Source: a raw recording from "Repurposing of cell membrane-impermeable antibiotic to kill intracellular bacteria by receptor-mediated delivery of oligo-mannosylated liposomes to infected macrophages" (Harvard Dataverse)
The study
The authors inject DiD-labelled liposomes containing the antibiotic gentamicin, with or without oligomeric mannose on their surface, into the hindbrain ventricle of zebrafish larvae with mCherry-labelled macrophages, and film them. No infection is described.

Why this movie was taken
It is one of seven larvae (three control, four mannosylated) filmed to compare the two formulations; this is fish 6, mannosylated. The Tg(mpeg1:Gal4-FF);Tg(UAS-E1b:nfsB.mCherry) larva received 1 nL at about 48 h post-fertilisation and was held in agarose with tricaine and PTU. The view covers head and yolk region. Magenta: macrophages (mCherry). Green: DiD (liposomes). Both have haze, and diffuse ventricle DiD also appears in magenta (inferred bleed-through), so white alone does not prove uptake. Stereomicroscope, 144 frames, 10 min apart, 2.58 µm per pixel; frame 1 is 1 h 20 min (archive) or 120 min (paper) after injection. Each frame is one automatically chosen best-focus plane of 10 over 486 µm, so cells can appear or vanish through focus. Contrast is fixed, without bleaching correction. Inferred artefacts: slight shift at 5 h 20 min, blur from about 18 h, jump and refocus at about 22 h 40 min; black borders from alignment.

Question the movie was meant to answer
Where are the liposome label and the macrophages over time, and does surface mannose affect how they relate?

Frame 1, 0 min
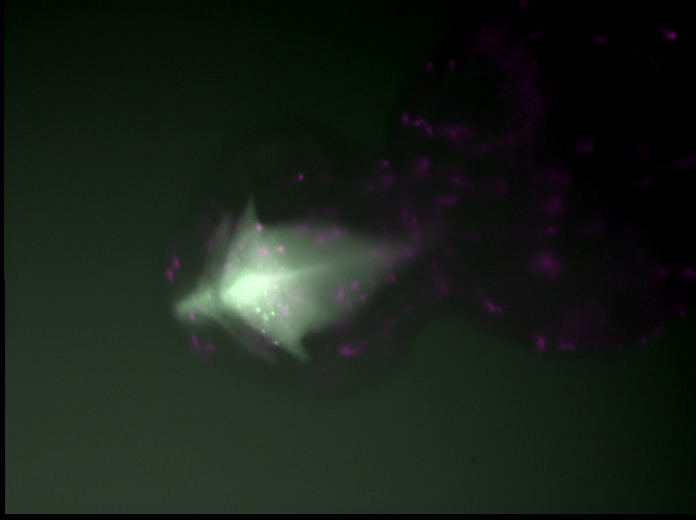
The hindbrain ventricle, a cavity filled with cerebrospinal fluid, lined by neuroepithelium and thinly roofed, is holding most of the injected liposomes. DiD fills its diamond shape, with pointed lateral recesses at the wide front end and a taper toward the trunk. Label also extends forward through the constriction at the midbrain-hindbrain boundary, so the ventricles connect and fluid has carried liposomes ahead. The sharp outline suggests that the lining largely retains them. DiD reports the lipid, not the gentamicin inside.

Macrophages, marked by mCherry, are the larva's main professional phagocytes at this age. In other work, early macrophages arise on the yolk, spread through the head and enter the brain, where some become microglia. Here they are scattered over the yolk, around the head and over or beside the ventricle. Mannose on the liposomes could engage mannose-binding receptors and promote uptake; the movie asks whether macrophages gather at the label or acquire it.

More than an hour has passed since injection, so this is not an untouched baseline. Small DiD-bright spots near one anterior side of the ventricle could be liposome clumps or label concentrated in cells. Several macrophages overlap the DiD, but in this projection-like view, with haze and bleed-through, that does not prove uptake.

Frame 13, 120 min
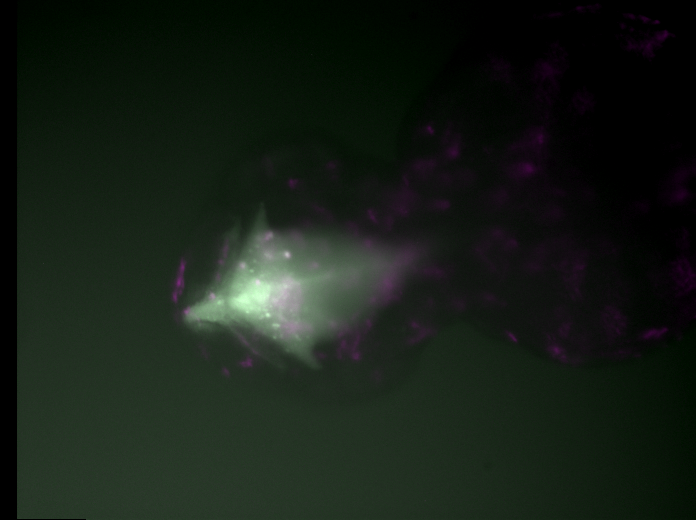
The hindbrain ventricle still retains much of the liposome label, while more of the visible DiD is now in discrete spots. Its outline and forward extension persist, but the diffuse signal, especially the bright anterior core, is weaker. Fluid mixing, clumping, uptake or clearance could each contribute, as could bleaching and the focal change near 60 min.

Bright spots now lie along both anterior sides of the ventricle, and several on one side coincide with compact mCherry signal. These are good candidates for macrophages holding liposomes. Some such overlap was present earlier, and the spots blur and resharpen with focus, so new uptake is not established. A hazy mCherry patch has appeared behind the DiD core. Because it is offset from the brightest label, bleed-through alone explains it poorly; defocused macrophages are possible.

Macrophages elsewhere remain motile: those at the front of the head change from compact to elongated, as crawling cells do, and those over the yolk rearrange. No mass movement toward the ventricle is evident, so any uptake so far could involve cells already nearby.

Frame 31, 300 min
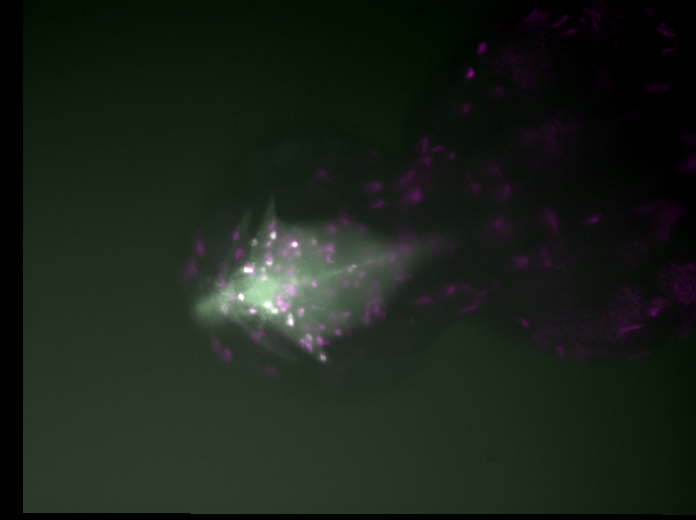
Macrophages are accumulating at the hindbrain ventricle, and liposome label is increasingly concentrated in bodies of about their size. The fine DiD specks along the anterior walls give way, gradually from about 180 min, to fewer-grained, brighter spots that coincide with compact mCherry signal, reaching out into one lateral recess, whose tip one body occupies from about 220 min. Meanwhile the diffuse DiD keeps fading. Phagocytosis, with liposomes packed into endosomes and lysosomes, would explain both trends. About half of the DiD spots now carry clearly more mCherry than bleed-through would give them, against a third at 120 min, so bleed-through alone is not enough; clumps stuck to cells or cells at another depth remain possible.

Many other macrophages over the ventricle carry little visible DiD, so proximity and label acquisition are separable. The hazy mCherry patch behind the core has resolved into several cells, supporting the defocused-macrophage reading. Sharper focus therefore inflates the apparent number of cells, but total mCherry over the anterior ventricle, corrected for bleed-through and little affected by focus, has roughly doubled since 120 min. Some recruitment is therefore likely, probably from nearby head tissue; rising reporter expression may add to it, and the yolk population is not visibly depleted.

DiD spots also now lie along the posterior midline, perhaps liposomes or labelled cells collecting in the ventricle's groove. One larva cannot show that mannose drives this.

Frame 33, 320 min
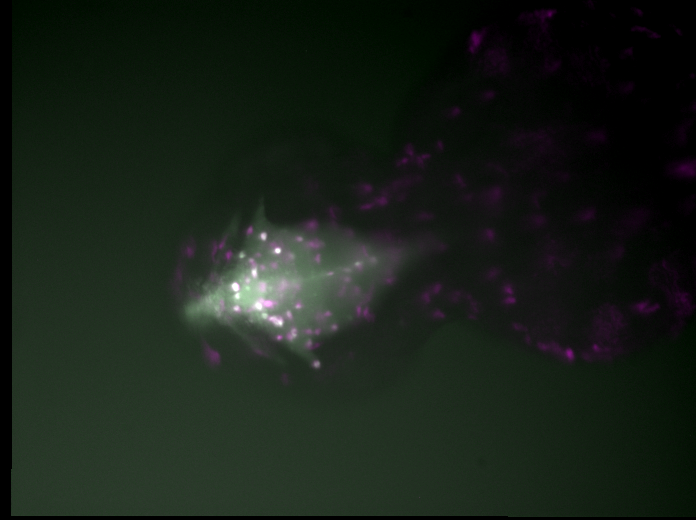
Macrophages and concentrated liposome label stay together at the hindbrain ventricle, with little sign of further recruitment in these 20 minutes. The bodies positive for both DiD and mCherry along the anterior walls persist through a brief defocus and whole-head shift, so they are stable structures, as expected if phagocytes are holding label in endosomes or lysosomes. One such body seems to move further toward the tip of its lateral recess, separating slightly from its neighbours. This displacement exceeds the head shift and would fit a loaded macrophage crawling, though a clump stuck to a cell could move likewise.

Several spots on the posterior midline now carry mCherry signal, making labelled macrophages more likely there, but focus and bleed-through limit this. Fine DiD grains near the midbrain-hindbrain boundary reappeared at 310 min as focus changed, so the earlier loss of specks was partly focal and not all liposomes have been gathered into larger bodies.

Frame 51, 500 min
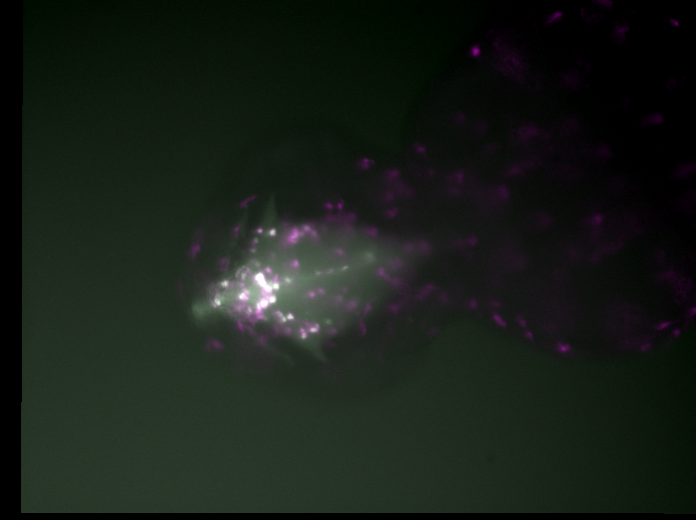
Label-bearing macrophages are probably gathering at the front of the hindbrain ventricle, near the midline behind the midbrain-hindbrain boundary. Bodies positive for DiD and mCherry, still mostly separate at 380 min, form a dense group by 410 min that persists, with changing arrangement, to 500 min. Diffuse DiD continues to fade around them. Ongoing uptake by cells crawling toward remaining liposomes would fit both trends, as would loaded cells or sticky clumps aggregating; bleaching could add to the fading, and overlap in the bright cluster prevents counting cells.

The body at the lateral recess tip is elongated at 440 min, and by 450 min a similar DiD- and mCherry-positive body lies nearly 40 µm nearer the ventricle while the tip has lost its DiD spot. It probably crawled back, as a loaded macrophage would. Macrophages over the posterior ventricle still show little distinct DiD, so loading remains uneven. The posterior midline spots keep their line but differ along it: those nearer the front carry mCherry above the bleed-through level, clearly at 410 min and modestly at 500 min, while the brightest spot, farther back, does not. Macrophages at some points of the line and bare liposome clumps at others would fit.

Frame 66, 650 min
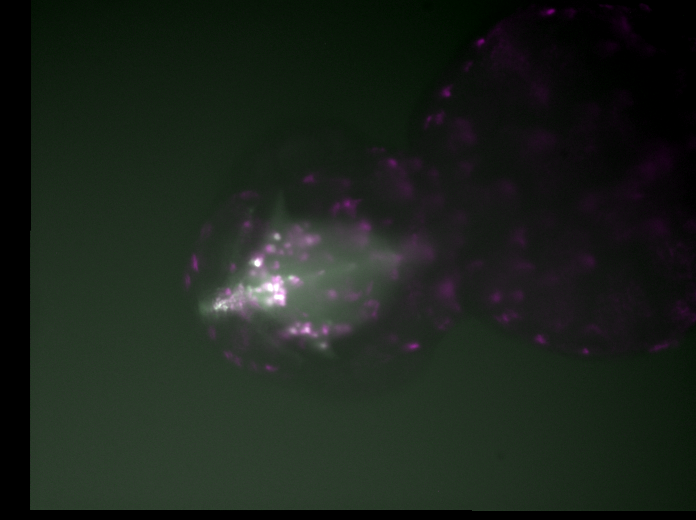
Label-bearing macrophages are probably still holding liposomes at the front of the hindbrain ventricle, but their arrangement is changing rather than simply tightening. The dense group of DiD- and mCherry-positive bodies stays largely merged from about 510 to 630 min, most compact near 540 min, then resolves into smaller bodies by 650 min. Cells separating would do this, but focus also changes, so loss of label cannot be inferred.

One DiD-bright body shifts gradually along the anterior wall away from the midbrain-hindbrain boundary, by nearly 40 µm between 560 and 620 min, farther than the head drifts. This fits a loaded macrophage crawling, although its mCherry is weak, so a carried clump is possible. Another body reaches the opposite lateral recess by about 610 min.

Fine DiD grains sharpen near the midbrain-hindbrain boundary while the posterior midline spots blur, which points to focus rather than new delivery. Macrophages farther back still carry little distinct DiD, so hours near the label have not loaded them all detectably.

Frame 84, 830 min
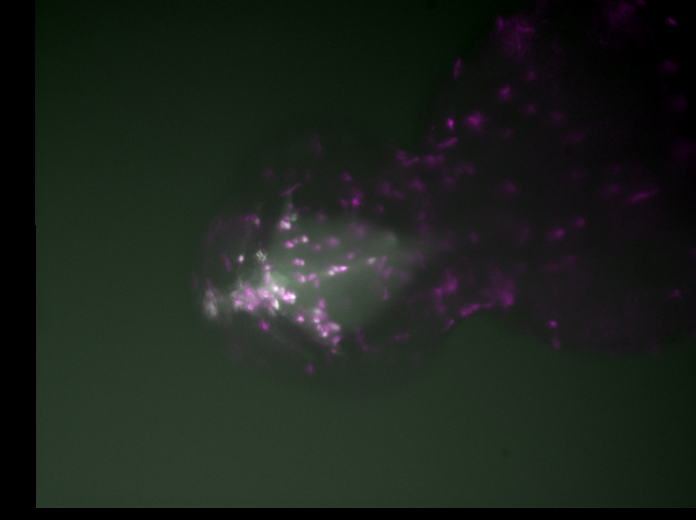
Label-bearing macrophages are probably spreading out along the ventricle's lining and midline, so the phase of gathering at the front seems to have given way to redistribution. The dense group of DiD- and mCherry-positive bodies, still merged at 680 min, loosens from about 710 min, and by 830 min smaller bodies run from it along one anterior wall toward the lateral recess, while others remain near the opposite recess. Crawling loaded phagocytes would do this, though focus changes and frames too far apart to follow each body leave individual routes unproven.

Along the posterior midline, macrophages now seem to lie on the line of DiD spots. From about 740 min several spots toward its front carry up to two or three times the mCherry that bleed-through would give, and from 790 min some of these bodies are elongated along the groove. The DiD-bright body farther back stays close to the bleed-through level for most of this time, as a bare clump would. Liposomes held in the groove could be attracting phagocytes, or loaded cells could be entering.

Some cells farther back now seem to carry DiD, but haze limits this. Diffuse DiD persists in the ventricle, so clearance is incomplete.

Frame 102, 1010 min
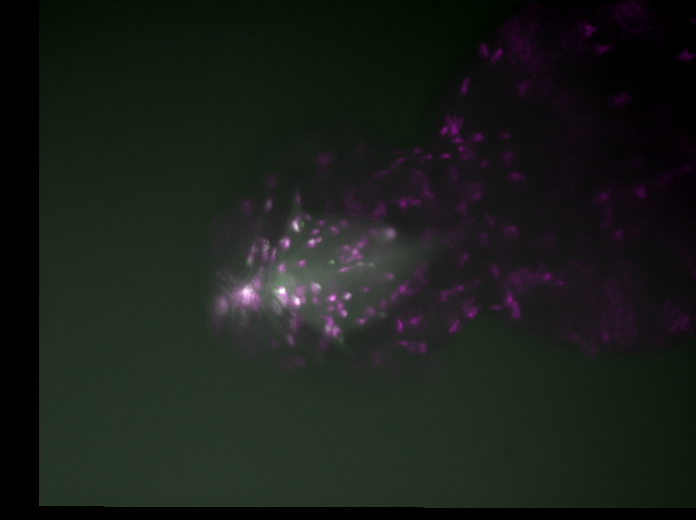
Label-bearing macrophages are probably continuing to disperse, now across the hindbrain ventricle as well as along its walls. The crowded bodies at the anterior midline give way to separate, rounded bodies across the anterior half, clearest from 950 min, while the cluster toward one lateral recess also loosens. Many carry both DiD and mCherry, as expected if phagocytes keep liposome lipid while moving, though individual paths cannot be followed. By 980 min the remaining midline band has two concentrations, one ahead of the ventricle and one at its front; the forward one is blurred at 1010 min, so cell loss there cannot be judged.

Over the posterior ventricle, more mCherry-positive cells are visible by 1010 min, several with little distinct DiD, suggesting arrival of unloaded macrophages or a focus change. The midline groove keeps a DiD line whose mCherry comes and goes, weak at 980 min, so liposomes held there and visited by macrophages now fit better than stable labelled cells alone. Diffuse DiD still fills the ventricle, so uptake and clearance remain incomplete.

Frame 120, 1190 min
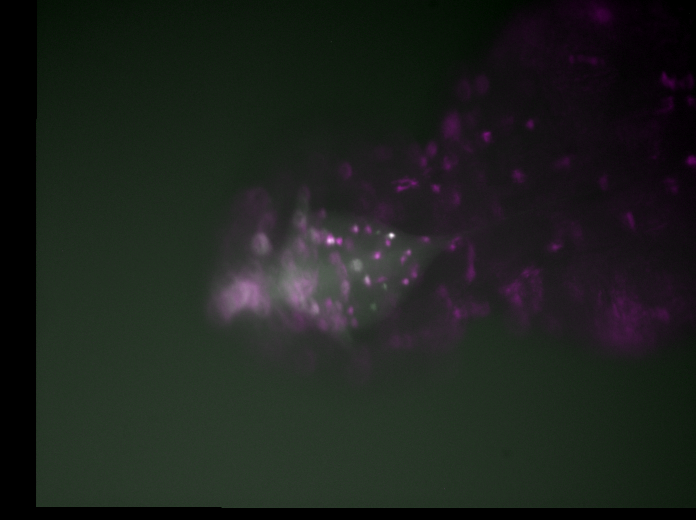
A label-bearing macrophage is probably crawling right across the hindbrain ventricle, the clearest sign so far that a motile cell carries liposomes. A compact body positive for both DiD and mCherry leaves the front midline at about 1030 min, runs along one anterior wall to the base of its lateral recess by 1060 min, turns back, crosses the midline between about 1120 and 1140 min and stays near the opposite anterior side to 1190 min. It covers 13 to 67 µm per 10 min, mostly about 3 to 5 µm per minute, and its mCherry stays above the bleed-through level. Frame spacing leaves its identity probable, especially at the longest step.

Two other DiD-rich bodies behave differently. One in the posterior midline groove is elongated at 1040 min and compact by 1070 min, then widens into a hazy ring near the same place by 1160 min, so it went out of focus rather than moved. The other, on the posterior side wall, sharpens from haze and barely moves. Neither carries much mCherry beyond bleed-through, which favours stuck aggregates over loaded cells.

Other macrophages keep rearranging over the posterior ventricle, some reaching its tapered hind end; most carry little distinct DiD. The front blurs progressively from about 1070 min, so gathering or dispersal cannot be judged there. Diffuse DiD persists.

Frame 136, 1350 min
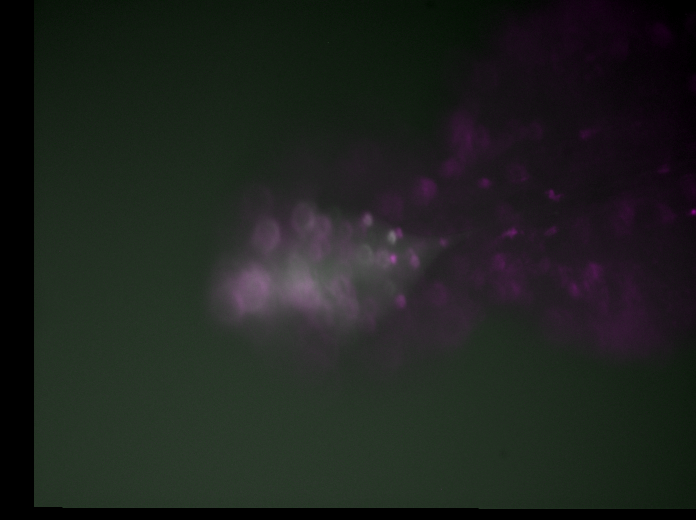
Some macrophages over the posterior hindbrain ventricle are still patrolling and meeting concentrated label, which would let them take up free liposomes or material from other loaded cells. A body positive for both DiD and mCherry seems to travel backward from the anterior side, probably the one that had crossed the ventricle. It meets other mCherry-positive cells near the hazy midline body by 1230 to 1240 min, overlaps that body at 1270 min, and reaches the DiD-rich body on the side wall by 1310 min, about 150 µm from where it was at 1190 min. By 1330 min an mCherry-positive body lies apart from the side-wall body again, so the meeting was brief. This fits a loaded macrophage crawling, though frame spacing leaves its identity uncertain, and neither overlap proves contact or transfer.

The side-wall body barely moves and, before the meeting, shows hardly more mCherry than bleed-through would give, so a stuck aggregate fits better than a settled phagocyte. The hazy midline body also persists to 1350 min.

Fewer macrophages are distinct by 1350 min, but the front blurs into rings as focus shifts, so neither departure nor death can be inferred. Diffuse DiD remains.

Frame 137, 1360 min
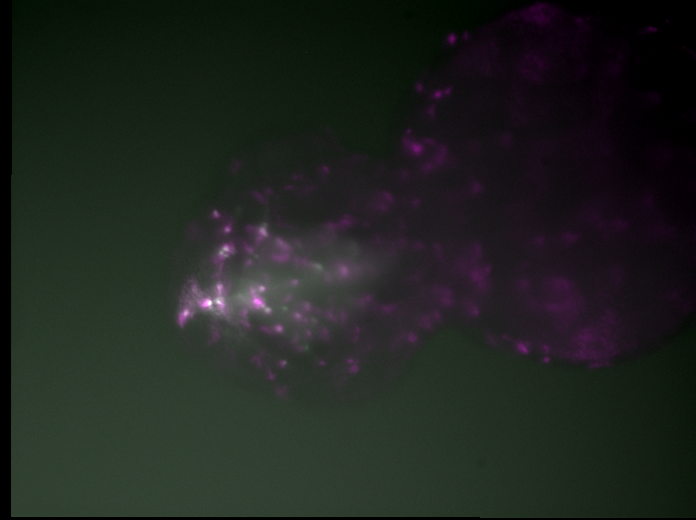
Macrophages are still abundant through the head after almost a day, and some of them probably hold liposome label. The larva or focal plane jumped between these frames, so the many mCherry-positive cells that appear at once around the brain and along the yolk edge did not arrive in 10 minutes. The rings at 1350 min were therefore probably blurred cells, and the apparent thinning of macrophages was a loss of focus.

Around the ventricle and front midline, most DiD spots coincide with mCherry-positive bodies, some of them elongated, and about half of the spots over the ventricle carry clearly more mCherry than bleed-through would give. A few DiD spots sit against one side of an mCherry peak. Both fit label packed into endosomes or lysosomes, although clumps stuck to cells remain possible. Many macrophages elsewhere show little DiD, so loading is still uneven.

A mesh-textured patch at the front of the head may be labelled or autofluorescent tissue. Diffuse DiD remains, but the posterior bodies can no longer be matched.

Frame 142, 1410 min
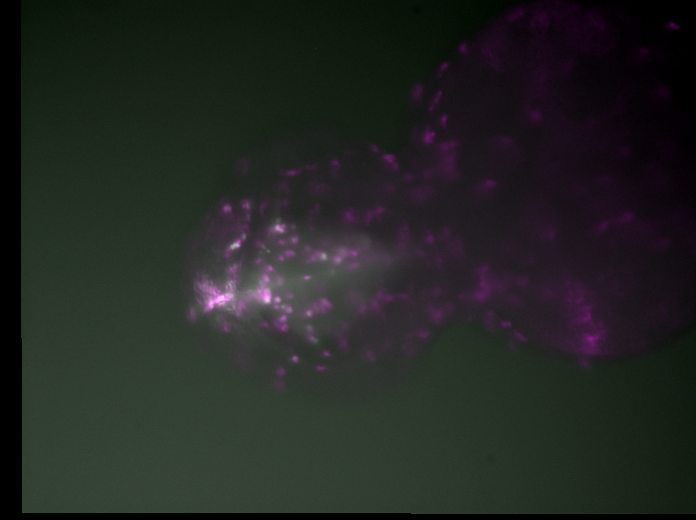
Macrophages, some probably loaded, are still crawling around the hindbrain ventricle after almost a day, with no clear net gathering or departure. On one side of the head's front, a DiD-bright, mCherry-positive body that was compact until 1380 min stretches out by 1390 min and stays elongated. Neighbouring spots stay compact, so blur explains this poorly; a loaded macrophage extending along a tissue boundary would fit, as would two cells lining up.

A hazy mCherry patch over the posterior ventricle resolves gradually into several cells, so the apparent rise in macrophages there is mainly refocusing. Some of these cells lie beside or overlap DiD spots, while others show little label, and a few DiD grains still lack clear mCherry. Uptake therefore remains uneven, with some liposomes perhaps still free.

The mesh-textured patch at the front sharpens into fine streaks but stays in place, favouring labelled or autofluorescent tissue over migrating cells. Diffuse DiD persists, so clearance is still incomplete.

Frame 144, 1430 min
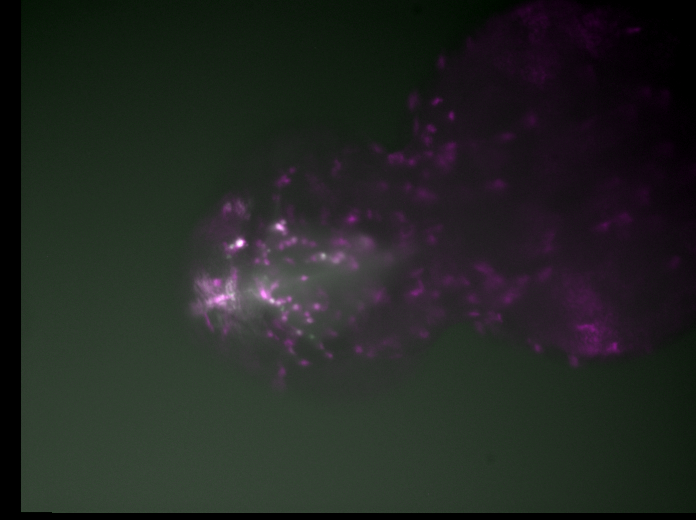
Macrophages keep changing shape and position around the hindbrain ventricle as the movie ends, and some still appear to hold liposome label. On one side of the head's front, the stretched DiD- and mCherry-positive body gains a stronger mCherry end at 1420 min and becomes one compact, bright body by 1430 min, with small DiD-richer spots beside it. A loaded macrophage retracting would fit, as would a second cell arriving over label, so my reading of one extended cell stays provisional.

At the front midline, the crowded group opens into a string of smaller bodies along one anterior wall. Cells probably spread along the lining, but shifting focus also helps separate them.

Farther back, a DiD spot stays beside mCherry-positive cells, while many macrophages show little label. Diffuse DiD remains, so after almost a day label and macrophages are associated but loading is uneven and clearance incomplete. Mannose's role needs the control larvae.

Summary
The hindbrain ventricle acts as a fluid reservoir in which liposomes and patrolling macrophages meet. At 0 min, already over an hour after injection, diffuse DiD fills the ventricle and extends forward through the midbrain-hindbrain boundary, while macrophages are scattered over head and yolk. By 300 to 320 min the diffuse label has faded, and DiD is concentrated in cell-sized bodies along the anterior walls, about half of them with more mCherry than bleed-through would give. Phagocytosis, with lipid held in endosomes and lysosomes, is the likeliest cause, although bleaching, clumping and focus contribute. Bleed-through-corrected mCherry over the anterior ventricle roughly triples by 300 min and levels off from about 600 min, so recruitment is probable.

These bodies form a dense anterior group by about 410 min, most merged from about 510 to 630 min. It loosens from about 710 min, and bodies spread along the walls by 830 min. From about 1030 min one body carrying both labels seems to cross the ventricle and later to reach the posterior side wall by 1310 min, while two DiD-rich bodies with little mCherry stay put. Blur from about 1070 min hides the front, and rings at 1350 min are defocused cells. After the refocus at 1360 min, DiD-associated macrophages are still present and rearranging to 1430 min, with weak diffuse DiD remaining.

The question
The movie answers the question partly. Label location is clear: mainly diffuse in the ventricle at 0 min, then increasingly punctate, with residual diffuse signal at 1430 min. Macrophages occupy head and yolk throughout and associate with DiD at the anterior ventricle by 300 to 320 min and at 830 min. Uptake is probable: many DiD spots exceed the bleed-through level of mCherry, and a body keeps both signals while seeming to crawl from 1030 to 1190 min. Overlap in depth prevents proof. Loading is uneven, and recruitment can only be estimated because focus and reporter expression also change. The mannose effect is not answered by this larva. In two control larvae of the same dataset, macrophages also increase over the ventricle and bodies carrying both labels also gather at its front, in one of them from the start, so mannose is not required for this. Whether it changes the rate or amount needs matched contrast and all seven larvae.

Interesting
1. Macrophages near label differ in apparent loading: many over the posterior ventricle show little distinct DiD at 320 min and later. They may lie outside the ventricular lining, or differ in receptors. I am fairly confident of the unevenness, not its cause. Confocal stacks with a labelled lining, plus mannose-receptor staining or knockdown, would separate these.

2. DiD-positive macrophages probably cluster anteriorly from about 410 min and loosen after 710 min. Local label could attract or hold them until it is consumed, or sticky clumps could bind them; anterior groups in the two controls argue against a mannose-specific cause. Confidence is moderate, because focus changes too. Three-dimensional tracking at one-minute intervals, with empty, unlabelled and buffer injections, would test this.

3. The posterior midline holds a line of DiD spots. Those toward its front carry variable mCherry (clear at 410 and 740 to 830 min, modest at 500 min, weak at 980 min), while the brightest ones farther back mostly show none beyond bleed-through. Cerebrospinal fluid flow may trap liposomes in the groove, or they may stick to the Reissner fiber, an extracellular thread that forms in the brain ventricles and central canal (PMC6089837), with macrophages visiting. Confidence is low to moderate. Inert beads, altered cilia-driven flow, Reissner fiber staining and macrophage ablation through the line's nitroreductase would distinguish trapping from cell transport.

